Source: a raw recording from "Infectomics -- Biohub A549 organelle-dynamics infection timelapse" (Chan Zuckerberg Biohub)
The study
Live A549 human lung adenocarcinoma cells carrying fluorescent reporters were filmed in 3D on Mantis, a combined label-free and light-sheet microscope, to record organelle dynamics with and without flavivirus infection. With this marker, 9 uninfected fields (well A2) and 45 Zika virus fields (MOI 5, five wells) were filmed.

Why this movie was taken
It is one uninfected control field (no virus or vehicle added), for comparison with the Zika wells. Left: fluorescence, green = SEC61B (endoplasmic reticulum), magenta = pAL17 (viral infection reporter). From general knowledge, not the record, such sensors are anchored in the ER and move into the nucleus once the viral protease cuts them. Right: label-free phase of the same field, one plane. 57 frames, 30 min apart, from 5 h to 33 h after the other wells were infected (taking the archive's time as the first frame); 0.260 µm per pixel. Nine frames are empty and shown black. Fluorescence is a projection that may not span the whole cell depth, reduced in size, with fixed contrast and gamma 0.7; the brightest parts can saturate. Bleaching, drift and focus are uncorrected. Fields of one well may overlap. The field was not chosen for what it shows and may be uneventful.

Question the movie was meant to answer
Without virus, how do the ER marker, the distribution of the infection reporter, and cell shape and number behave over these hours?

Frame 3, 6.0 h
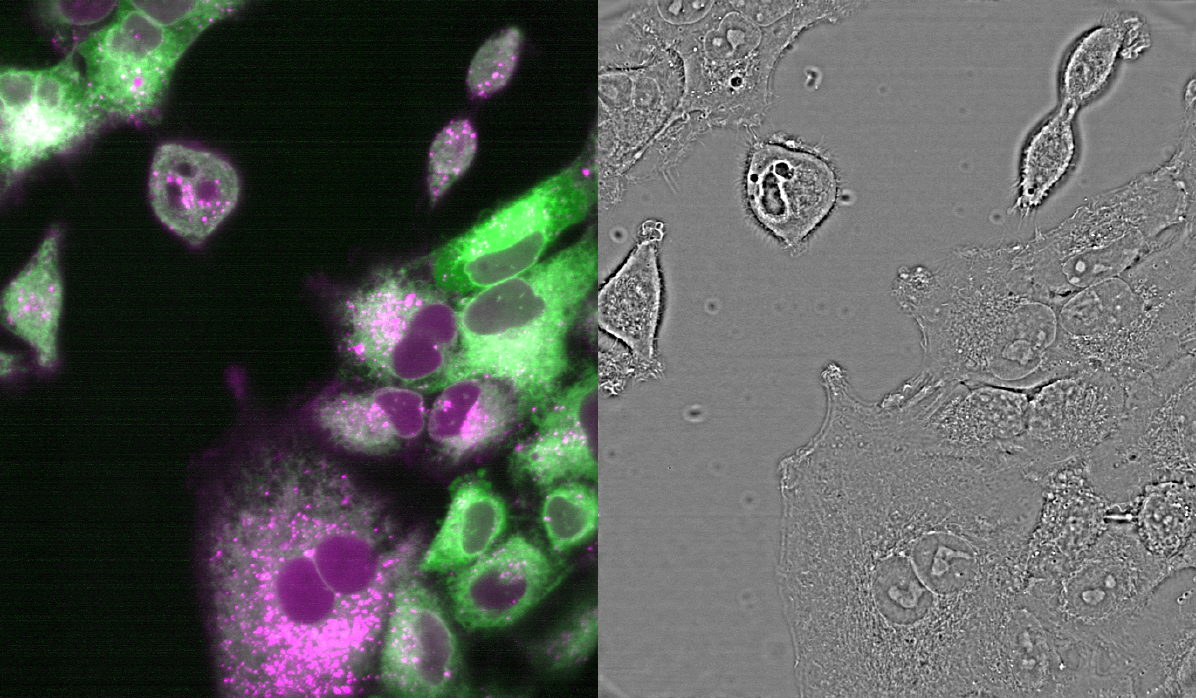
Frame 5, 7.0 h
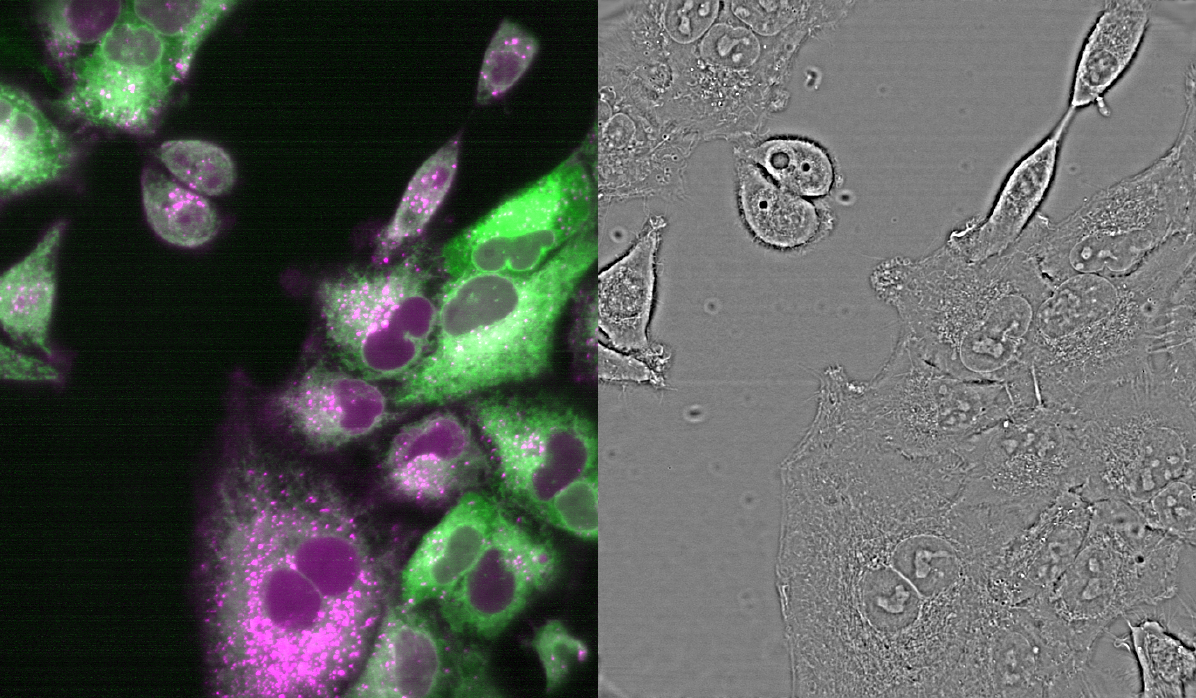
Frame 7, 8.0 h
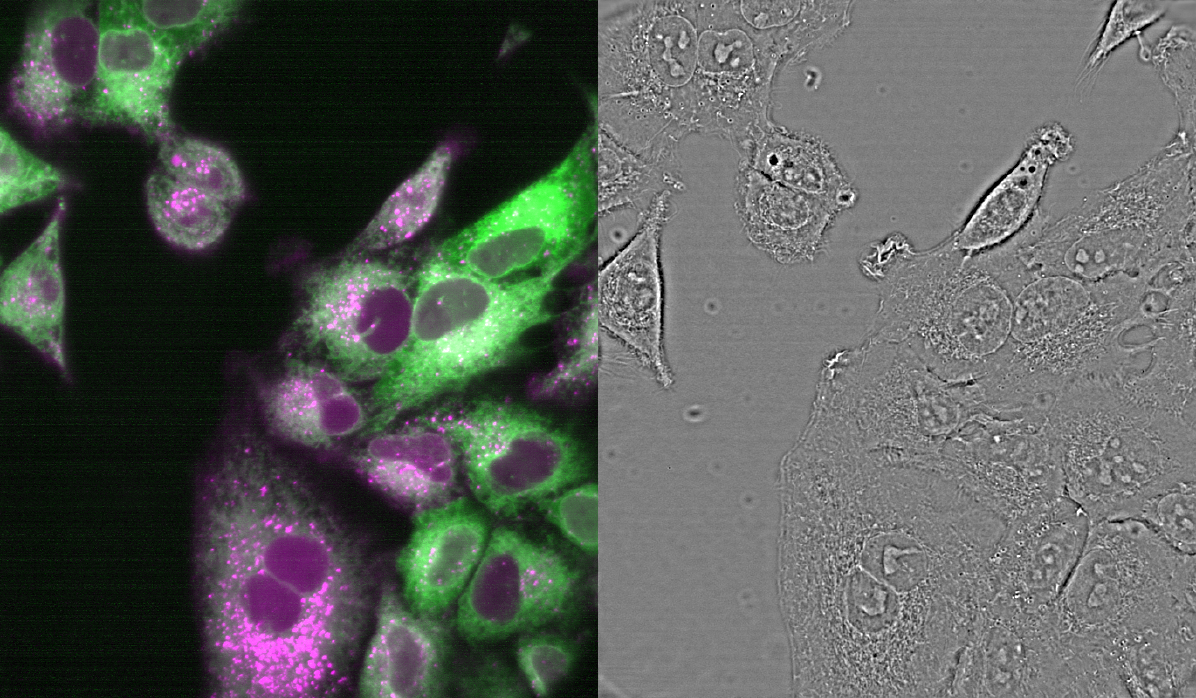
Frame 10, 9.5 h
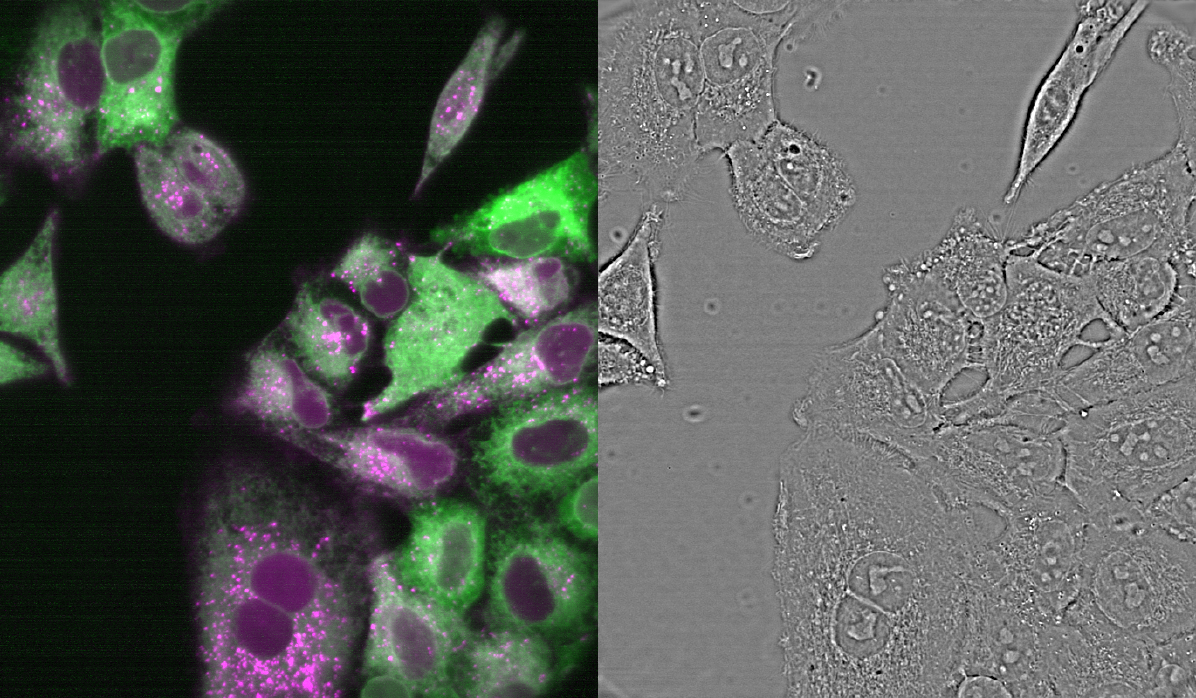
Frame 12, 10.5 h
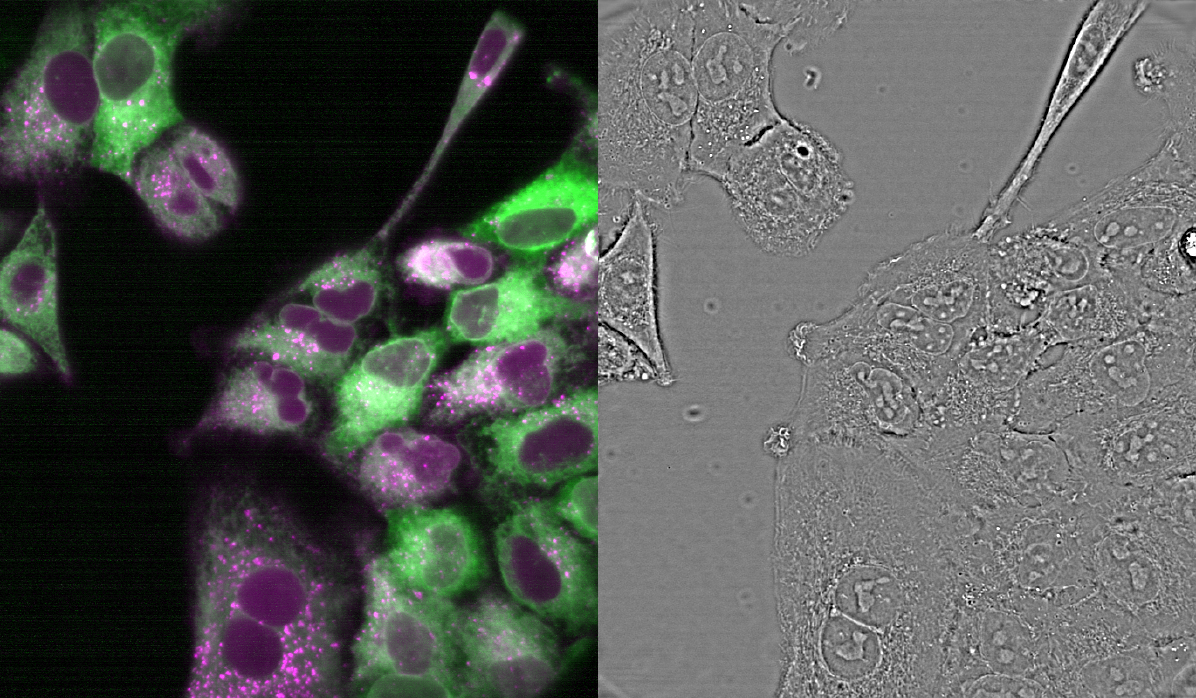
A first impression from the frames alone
Complete cell cycles can be followed, and sisters stay nearly synchronous, so the late division wave looks like the second generation of the early one. The SEC61B-bright cell's two daughters appear at about 10.0 h and can be followed to their own divisions. One moves to the free edge, rounds at 28.0 h and has divided by 28.5 h. The other is the deeply notched cell, which divides between 29.0 and 29.5 h. That gives roughly 18.5 and 19.5 h, within about an hour of each other despite different positions and nuclear shapes. One daughter of the upper free-edge cell (born by 9.5 h) seems to be the edge cell dividing at 28.0 h, and one lower free-edge daughter (born by 6.0 h) seems to be the cell that loses nuclear pAL17 at 30.5 h, about 24 to 25 h later. The lull near 19-21.5 h and the later wave may therefore reflect a partly synchronised cohort rather than density or space. Sister cycle correlation is known in many cell lines. The lineages were followed by eye at 30 min sampling, so identity swaps are possible. For the Zika comparison, division counts would depend on cohort phase.

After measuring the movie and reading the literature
Late divisions are mostly daughters of early ones
In one field of uninfected lung-cancer cells, 9 of the 11 divisions seen late in the film were cells whose mothers had divided in the first hours, with sisters dividing 1 to 2 hours apart, which ordinary unsynchronised growth can also produce.

What could not be tested comes first. Full 3D tracking, a blind second scorer and division rates in all nine control fields were not possible or not done; the five control movies opened amount to two independent strips. One Zika field showed no division at 17.5-23 h, but its cells are largely infected and some are dying, so it says nothing about cohort phase.

The reader's four named lineages hold. The SEC61B-bright mother becomes two cells at 10.0 h; her daughters divide by 28.5 and 29.5 h. The upper and lower edge daughters divide by 28.0 and 31.0 h. Following the sisters the reader left out gives wider gaps: the upper pair and the lower pair each differ by about 2 h. A further pair differs by about 1 h. So 'within about an hour' is true of two of four pairs.

With two pairs from other fields, sisters differ by 1.17 h and non-sisters by 2.38 h on a 21.3 h cycle (p 0.022). Against this, the main field alone gives p 0.066, dropping one pair 0.068 and dropping two 0.24. By clock time sisters were 1.5 h apart and unrelated cells 1.8 h. The film's end does not by itself create the similarity: independent sisters forced to finish by 33 h reached the observed correlation in 1.3-2.6% of simulations, although under the tightest setting the mean gap was not unusual (P 0.094).

Nine of eleven main-field divisions from 26 h are second generation; with the neighbouring border area it is ten of fourteen. The generational reading is seen. The synchronised cohort is not established. Asynchronous simulations leave a gap of at least 3.5 h in 17-81% of runs and reach nine of eleven in 3-25%, with a mean share of 0.45-0.64, so mild local clustering remains possible. The lull, empty in fluorescence and phase, is not shared by the second strip, with one clear division at 20.0-20.5 h and a probable second. Density was not measured.

Could the data handling produce this? The projection may omit cell depth, so a rounded cell could dim, as LE1 did; phase recovered that case and showed no hidden mitosis in the lull. Blank frame 9 blurs only the EU birth by 0.5 h. Cropping hides one LE1 daughter and makes border cells less certain. No averaging is involved.

The record is silent. The nearest paper opened reports sister correlation 0.73 in 80 HCT116 pairs; A549 control doubling of 19 h is also published. What remains is a small further example.

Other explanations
1. Partly synchronised cohort (about 12%). For: second-generation share above the simulated mean in all nine settings, P 0.03-0.25. Against: the second strip divides during the lull. Not excluded: local synchrony in this island. 2. Density or space (low, untested): no local density was measured; late dividers include edge and interior cells. 3. Identity swaps: low for G, EU2, LE2 and the second-strip pair; higher for LE1, EU1 and GB at the frame border; highest for A, where A2 crosses a neighbour at f12-f18. 4. Truncation at 33 h: alone does not explain the ICC, but cycles over 23-27.5 h cannot be scored. 5. Projection or single-plane phase hiding divisions: see report.

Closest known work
Nearest opened: PMC6299096 (passages): untreated HCT116, sister intermitotic correlation 0.73 in 80 pairs, with evidence that proximity does not explain shared fate after drug. Same phenomenon and similar size; different line and far larger sample. PMC6039982 (passages): A549 tracking, control doubling time 19 h, symmetric pedigrees under a toxin; same line; the passages I read give no untreated sister interval correlation. Not opened, abstract only: PMC6303304 (sister cycle correlations in micro-trenches); PMC13624361 (lineage synchrony in untreated MDA-MB-468). What is left as new: only the six A549 pairs in this dataset, a small further example.

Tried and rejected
Template tracking as proof of identity (drifted). LE1 undivided at 33 h (rejected by phase rounding). Lull shared across the well (not found in the second strip). Truncation as the whole cause of sister similarity. Zika field as a test of cohort phase (infected and dying cells). Five control fields as replicates. Not run: nuclear tracking in the 3D stacks, a blind second scorer, local density, full division-rate counts in all fields and wells.

